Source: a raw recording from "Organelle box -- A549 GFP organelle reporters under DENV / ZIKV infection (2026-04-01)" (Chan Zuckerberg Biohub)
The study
Live human A549 lung adenocarcinoma cells, each well carrying one GFP-tagged organelle marker (SEC61B, TOMM20, EEA1 or CLTA), were imaged in 3D every 6 h on a spinning-disk confocal, uninfected or with dengue or Zika virus added. Each condition had two wells per marker.

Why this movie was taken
It is one of 17 uninfected control fields with the CLTA marker (wells D1, D2), a baseline for the infected wells; it was not selected for any event. Left: GFP-tagged CLTA, marking clathrin-coated vesicles, as a maximum projection that may not span the full cell depth, shown with gamma 0.7 and fixed contrast; the brightest parts can saturate. Right: label-free phase, one plane, reconstructed from brightfield. There are only 4 frames, at 0, 6, 12 and 18 h after the first; filming began a few hours after virus was added to the infected wells. Scale 0.352 µm per pixel. Cells can move, divide or detach unseen between frames. Bleaching, drift and focus are uncorrected; machine-predicted nucleus and membrane channels are not shown. Fields from one well may overlap.

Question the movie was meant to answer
Without virus, how do the CLTA signal and the cells' number, shape and arrangement compare across the four time points, and does anything change?

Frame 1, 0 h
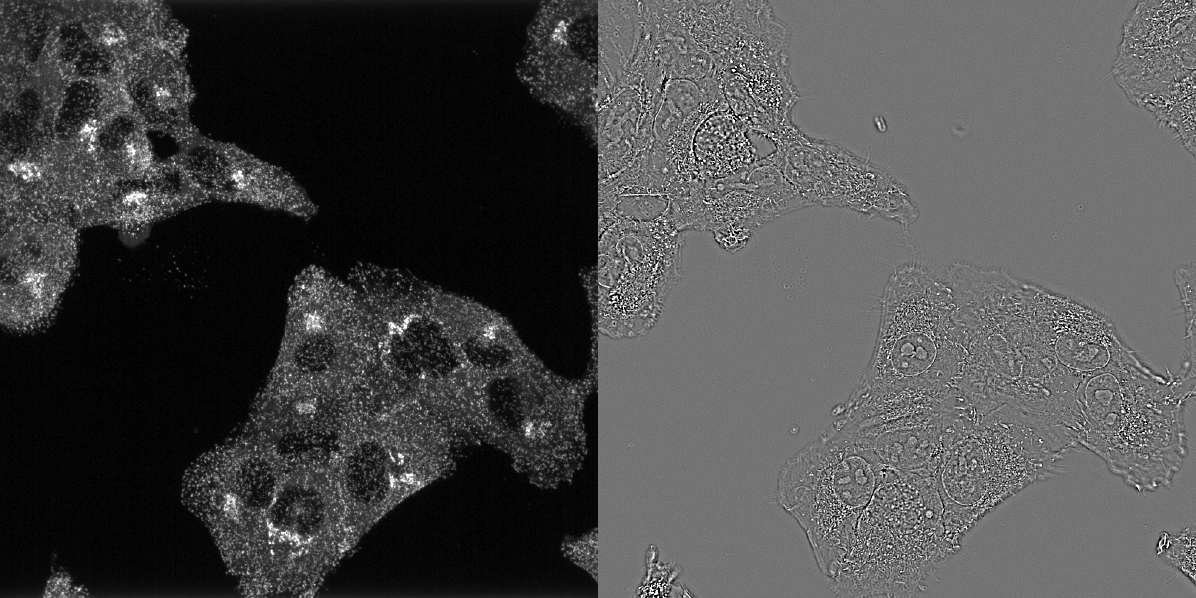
These A549 cells are lung epithelial cells that grow as adherent islands. CLTA is a light chain of clathrin, whose three-legged complexes assemble into cages that bud vesicles from the plasma membrane during endocytosis and from the trans-Golgi network and endosomes during sorting. Coats form and disassemble within seconds to minutes, so images 6 h apart can show where the clathrin pool sits, but not individual uptake events. Dengue and Zika are known to enter many cell types largely through clathrin-coated pits (PMC2592694, PMC6500006); this uninfected field shows what time in culture alone does to the marker and the cells.

At the start the clathrin system looks well organised. Cells carry scattered CLTA puncta, probably mostly coated pits and vesicles, over a dimmer haze consistent with unassembled cytosolic clathrin. Most also have a bright cluster beside the nucleus, probably trans-Golgi and nearby endosomes. Nuclei exclude the haze; puncta over them probably lie on membrane above or below.

Most cells in the two main islands are spread, with nucleoli in phase, and free substrate is ample. One cell beside a small hole in the upper island is rounded and coarsely granular in phase, but a nuclear gap and a cluster within its outline argue against mitosis, unless they belong to a cell beneath. Another upper-island cell tapers toward the lower island, and fine fibres already span the gap from its tip; they may be exploring filopodia or the last links of a recent separation. A bleb on that island holds haze but few puncta, and sparse puncta on bare substrate may be membrane left by a departed cell.

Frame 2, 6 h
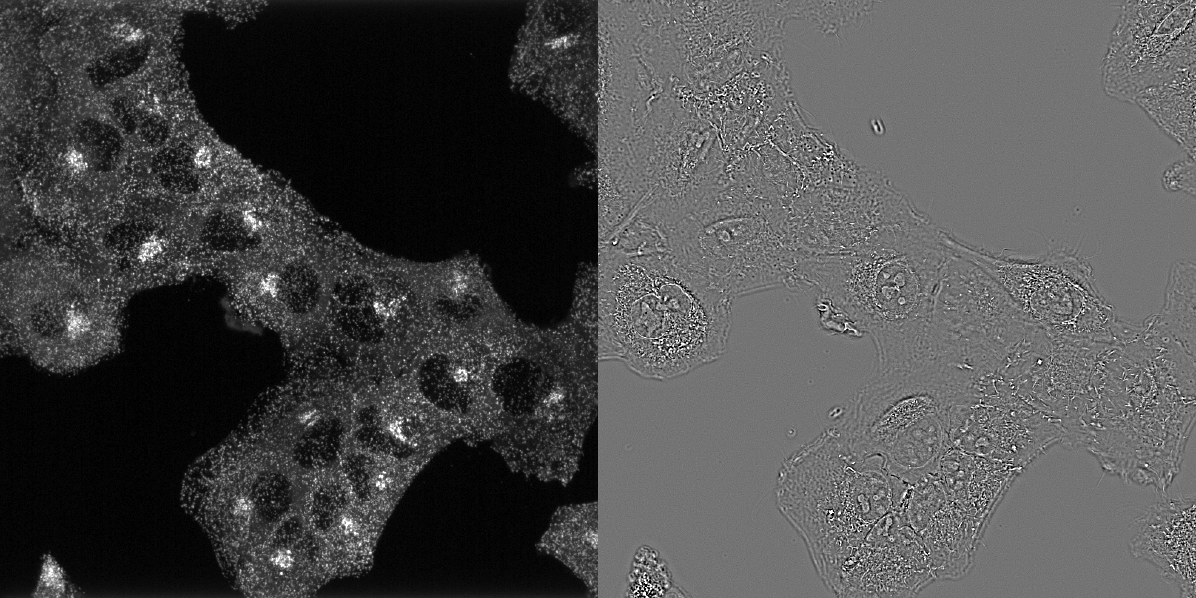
The two islands have merged into one continuous epithelial sheet, and the cells' cover has grown from about 41% to 53% of the field. Nucleated cells now fill the gap that the fibres crossed. One of them has a nucleus with the same size and similar nucleoli as the lower island's foremost cell at 0 h; if it is that cell, its nucleus moved about 23 µm toward the upper island. Cells therefore probably advanced from both sides, although the closure cannot show whether the tapered cell was protruding or retracting at 0 h. The small hole inside the upper island has also closed. Much of the substrate that carried isolated puncta now lies under cells.

Small, closely spaced nuclei appear in the lower part of the sheet, where fewer, larger nuclei lay before, and a small pair sits in the upper part, near where the rounded cell stood. Divisions within the interval probably explain these, although no mitosis was caught and rearrangement could contribute.

CLTA keeps its basic pattern of puncta over haze plus a juxtanuclear cluster. Several clusters look more compact than the earlier irregular ones, perhaps from Golgi-endosome rearrangement or changed cell shape. Puncta also populate the bridge, consistent with clathrin coats there. A puncta-poor, hazy fragment at its edge may be a bleb or debris.

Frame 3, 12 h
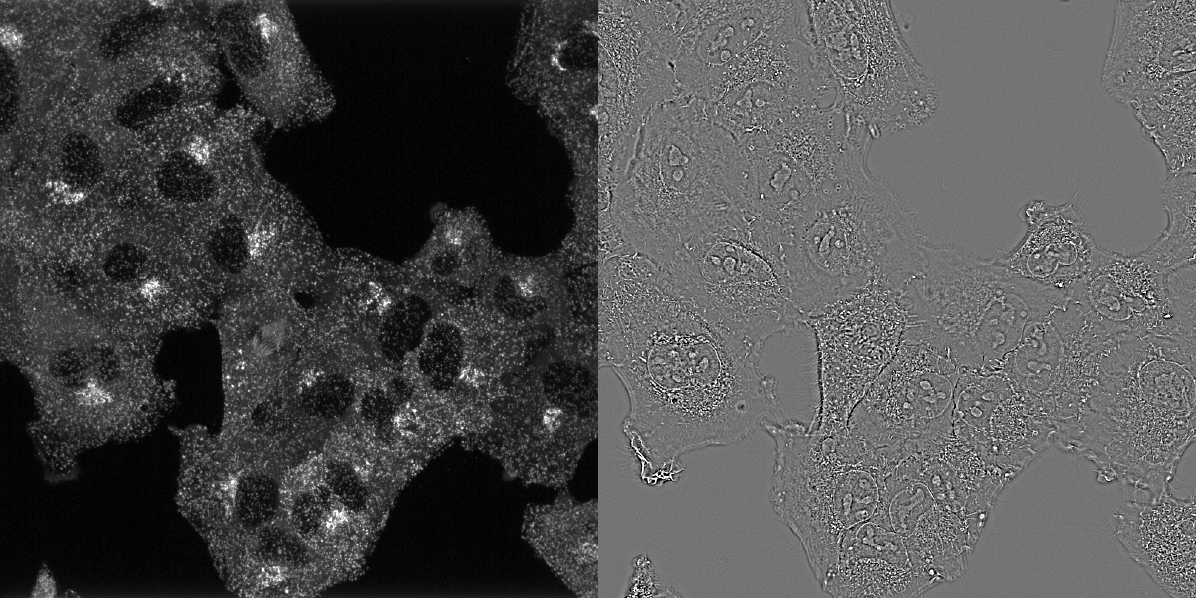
A cell beside the notch in the sheet is now probably in mitosis. It lacks an interphase nucleus and a juxtanuclear cluster, and its CLTA haze forms a fibrous, spindle-shaped body. That body has two brighter lobes about 7 µm apart with a thin dim band between them, continuous with a dark patch at its side, as expected if chromosomes lie across its middle. In other cells, clathrin binds the mitotic spindle with TACC3 and ch-TOG, cross-linking kinetochore microtubules (PMC7875487). Larger bright spots scattered nearby fit dispersed Golgi or endosomal membrane. The hazy fragment seen close by at 6 h could have been engulfed or covered, but the fibres, the lobes and the missing nucleus favour a spindle. The cell has not fully rounded, yet its edges have probably drawn in: fine fibres, probably retraction fibres, fringe it on both sides. It may be near metaphase, but no DNA marker confirms this.

The sheet stays connected while its edges remodel: a cell from the upper part now extends into the free space, the notch has narrowed, and a cell on the opposite margin has drawn in and carries blebs. Cover rises to about 67% of the field.

Interphase cells keep puncta and juxtanuclear clusters. Several clusters are again irregular, so the compaction noted at 6 h was not a lasting trend.

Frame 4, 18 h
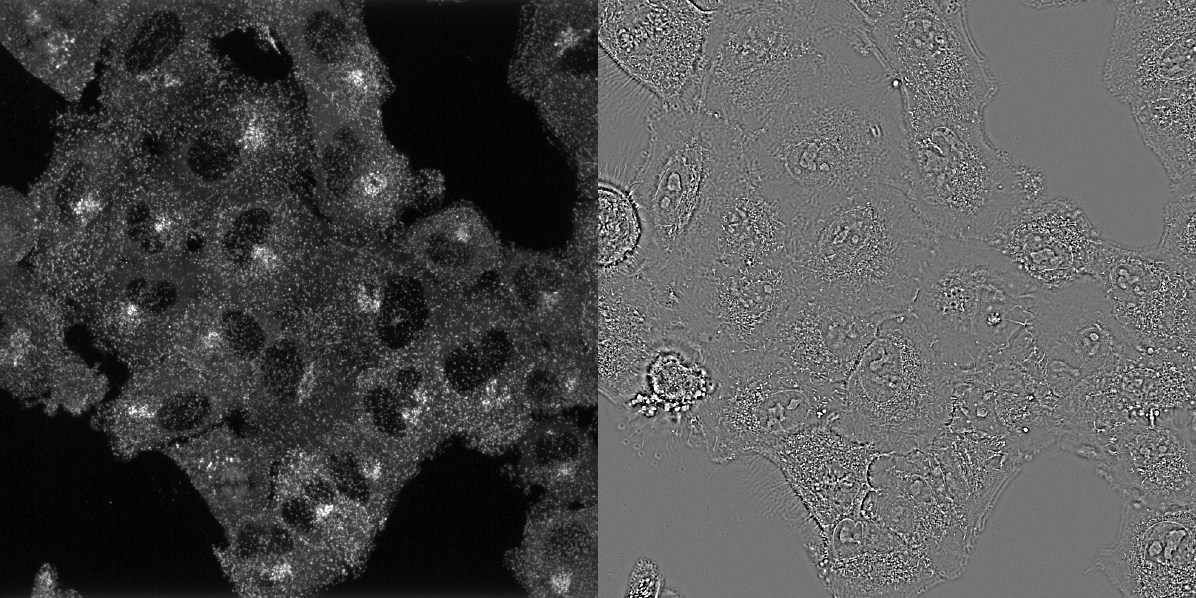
The sheet is still growing and rearranging. Cells have filled most of the notch, while a cell or cells from the upper part have advanced far into the free space. Elsewhere cells have drawn back: gaps have opened, the largest about 750 µm² at the field's margin, so cover rises only from about 67% to 72%. Interphase nuclei now occupy the former spindle region, consistent with mitotic exit, but six unseen hours prevent tracing the daughters.

Another cell at the lower margin is very probably in metaphase. A dark, straight band about 16 µm long, probably the chromosome plate, excludes CLTA between two hazy lobes, probably the half-spindles; the band coincides with coarse granules in phase. The cell has no interphase nucleus, its large CLTA spots are scattered, and fibres fringe its edge. A549 mitosis averaged about 30 min in one study (PMC3180452), so this is probably not the 12 h cell unless that cell arrested. A cell at the upper corner shares the scattered spots, granular phase and fringe, and may be a third. On the left margin, one cell is rounded, perhaps for mitosis, and another is strongly contracted and blebbing, possibly dying or detaching.

CLTA puncta and juxtanuclear clusters persist, but across 18 h mean puncta brightness above the haze falls about 18%. A similar fall in the other uninfected fields examined suggests bleaching or a shared culture effect. One cluster forms a ring, perhaps Golgi-endosomal membrane around the centrosome. Uninfected culture alone is therefore accompanied by crowding, division, shape changes and occasional blebbing.

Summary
A549 cells grow as adherent epithelial islands that spread, crawl and divide, while clathrin cycles between cytosol and membrane coats too quickly for 6 h sampling to follow. At 0 h, CLTA marks scattered puncta, probably mostly coated pits and vesicles, plus a juxtanuclear cluster, probably trans-Golgi and endosomes, over a cytosolic haze. Two main islands are separated by free substrate that a few fine fibres span. By 6 h they have joined into one sheet, and small, close-set nuclei suggest divisions. At 12 h one cell has no interphase nucleus or juxtanuclear cluster and carries CLTA on a fibrous, two-lobed, probably spindle, body; other cells advance or draw in. By 18 h interphase nuclei occupy that region, and another cell, at the lower margin, is very probably in metaphase, with a dark plate-like band between two CLTA lobes. Cells have filled most of the notch and pushed into free space, gaps have opened where others drew back, and one left-margin cell is contracted and blebbing. The clathrin pattern persists through this remodelling, though its puncta dim, so the cells maintain or rebuild it as they crowd and divide.

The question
Partly answered. CLTA puncta and juxtanuclear clusters are present in interphase cells in all four frames, and their arrangement shows no lasting trend; the compact clusters at 6 h are again often irregular at 12 h. Brightness does change: puncta stand about 18% less above the haze by 18 h. The same fall occurs in three other uninfected fields and one dengue field, so it probably reflects bleaching or a shared culture effect and should not be read as infection. Cell number and cover also change. Cover rises from about 41% to 53%, 67% and 72% of the field. More nuclei lie in the field by 18 h, probably through division plus entry from outside it, and the islands merge between 0 and 6 h. Shapes vary through spreading, probable mitosis (12 and 18 h) and blebbing (0, 12 and 18 h). One field without tracking cannot separate division from migration, and intensity comparisons are limited by bleaching, focus, projection depth and saturation. Infected wells must be judged against this crowding, dimming and occasional blebbing.

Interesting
1. At 12 and 18 h the probable mitotic cells remain broad rather than fully rounded, with fibres along their drawn-in edges. They may be dividing while partly flattened, anchored by adhesions that outlast focal adhesions, as reported in other cells (PMC10920918). I am confident of mitosis, and of metaphase at 18 h, less so of the 12 h stage. Imaging every few minutes with DNA and tubulin dyes would settle it; TACC3 depletion would test how clathrin is recruited.

2. At 18 h one juxtanuclear CLTA cluster forms a ring. Golgi-endosomal membrane may surround the centrosome, or it may be a swollen compartment or a projection effect. Confidence is low. Staining for TGN46, EEA1 and pericentrin in 3D would distinguish these.

3. CLTA puncta sit on bare substrate near the upper island at 0 h, and faint ones lie among the fibres beside the metaphase cell at 18 h. Retracting cells may leave clathrin-bearing membrane behind. The fibres are probably retraction fibres; their link to the puncta is a guess, and in C2C12 cells clathrin is lost from the adhesions anchoring mitotic fibres (PMC10920918). Fast imaging with a membrane dye, plus integrin staining, could show whether adhesive clathrin structures are shed.

